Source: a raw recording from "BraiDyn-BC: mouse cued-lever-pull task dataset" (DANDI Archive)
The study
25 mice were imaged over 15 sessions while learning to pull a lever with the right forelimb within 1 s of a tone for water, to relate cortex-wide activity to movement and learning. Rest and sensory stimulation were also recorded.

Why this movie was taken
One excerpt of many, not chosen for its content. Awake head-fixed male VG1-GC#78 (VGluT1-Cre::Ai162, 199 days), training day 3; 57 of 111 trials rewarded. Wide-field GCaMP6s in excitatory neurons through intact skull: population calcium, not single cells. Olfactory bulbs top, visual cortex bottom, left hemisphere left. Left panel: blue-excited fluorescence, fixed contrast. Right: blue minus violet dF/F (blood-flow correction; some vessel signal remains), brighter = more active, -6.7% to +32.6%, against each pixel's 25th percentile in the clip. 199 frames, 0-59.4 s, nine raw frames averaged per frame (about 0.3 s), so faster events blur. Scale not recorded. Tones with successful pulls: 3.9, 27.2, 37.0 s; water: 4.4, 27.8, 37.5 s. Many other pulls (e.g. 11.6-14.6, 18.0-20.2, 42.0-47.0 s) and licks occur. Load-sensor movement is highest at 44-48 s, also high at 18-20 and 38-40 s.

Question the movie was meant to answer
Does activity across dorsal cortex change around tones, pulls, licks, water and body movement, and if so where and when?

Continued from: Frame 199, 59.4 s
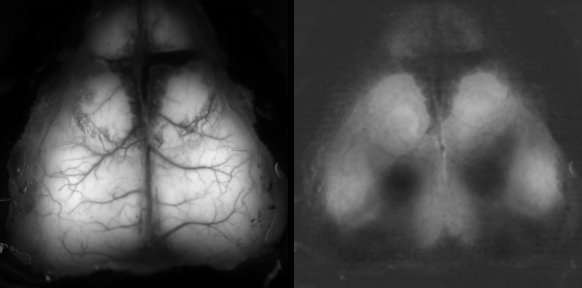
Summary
The dorsal cortex of this mouse alternates between largely bilateral network states, which GCaMP6s reports as pooled calcium in excitatory neurons. In the commonest sequence, medial frontal (probably secondary motor) and lateral somatosensory populations rise first, sometimes with retrosplenial cortex, while limb-parietal cortex stays low. Limb somatosensory cortex then takes over, often with anterolateral strips, before activity falls into a trough. Versions of this recur every few seconds, mostly around lever pulls and licks, including around 2.7-7.8, 11.4-14.1, 22.5-24.9 and 52.2-54.9 s, with a new frontal phase at the 59.2 s pull. The order is not fixed: near 33 s limb cortex activates without a frontal lead. Limb activation is strong and sustained at 18.9-20.1, 37.8-39.3 and 45.0-46.8 s, during pulling and vigorous movement. The near-symmetry suggests shared thalamic, callosal or arousal input, with movement and sensory feedback probably prolonging the limb phase.

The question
Yes for pulls, licks and body movement; no for tone and water. Averaged over 14 pull onsets, medial frontal activity peaks about 0.3 s after onset (5%), limb cortex about 0.9 s (12%) and the bulbs about 1.5 s (8%), beyond what shifted times give. Twelve of 14 medial frontal peaks lie within 0.6 s of a pull or lick onset, where about six are expected. Pulls and licks mostly start together, so their effects cannot be separated; a pull without licks at 13.0 s was followed by a trough. Limb activity also follows body movement closely (r = 0.89 over 2 s means). Tone and water occur only three times, close to pulls, and frontal activity precedes the first two tones. In a later session of this mouse, nine missed tones were not followed by the sequence. Anterolateral strips fade late in the 27.9-29.4 s licking and rise after it, so they do not simply report tongue contact. One clip cannot address learning.

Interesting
First, frontal activity often starts rising half a second to 2 s before a pull or tone. This could be preparation or a slow fluctuation that sets when the mouse acts; in other mice, self-initiated pulls fall at particular phases of slow cortical oscillations (PMC9671502). At rest the same mouse again shows frontal peaks at pulls, so the task is not required. Face and pupil video, lever force and silencing of secondary motor cortex before pulls would test this.

Second, paired frontal troughs appear beside strong limb activity. Those near 20 s are partly present in the uncorrected fluorescence, but at 45-48.6 s it stays at or above reference, so blood correction creates most of the depth. GFP control mice would measure this, and imaging frontal interneurons would test inhibition.

Third, the bulbs partly dissociate from cortex: they rise before the limb surge near 45 s and brighten at 57.6 s as cortex falls. Sniffing-driven mitral and tufted cell activity is plausible but a guess. A nasal flow or temperature sensor, plus naris occlusion, would test it.

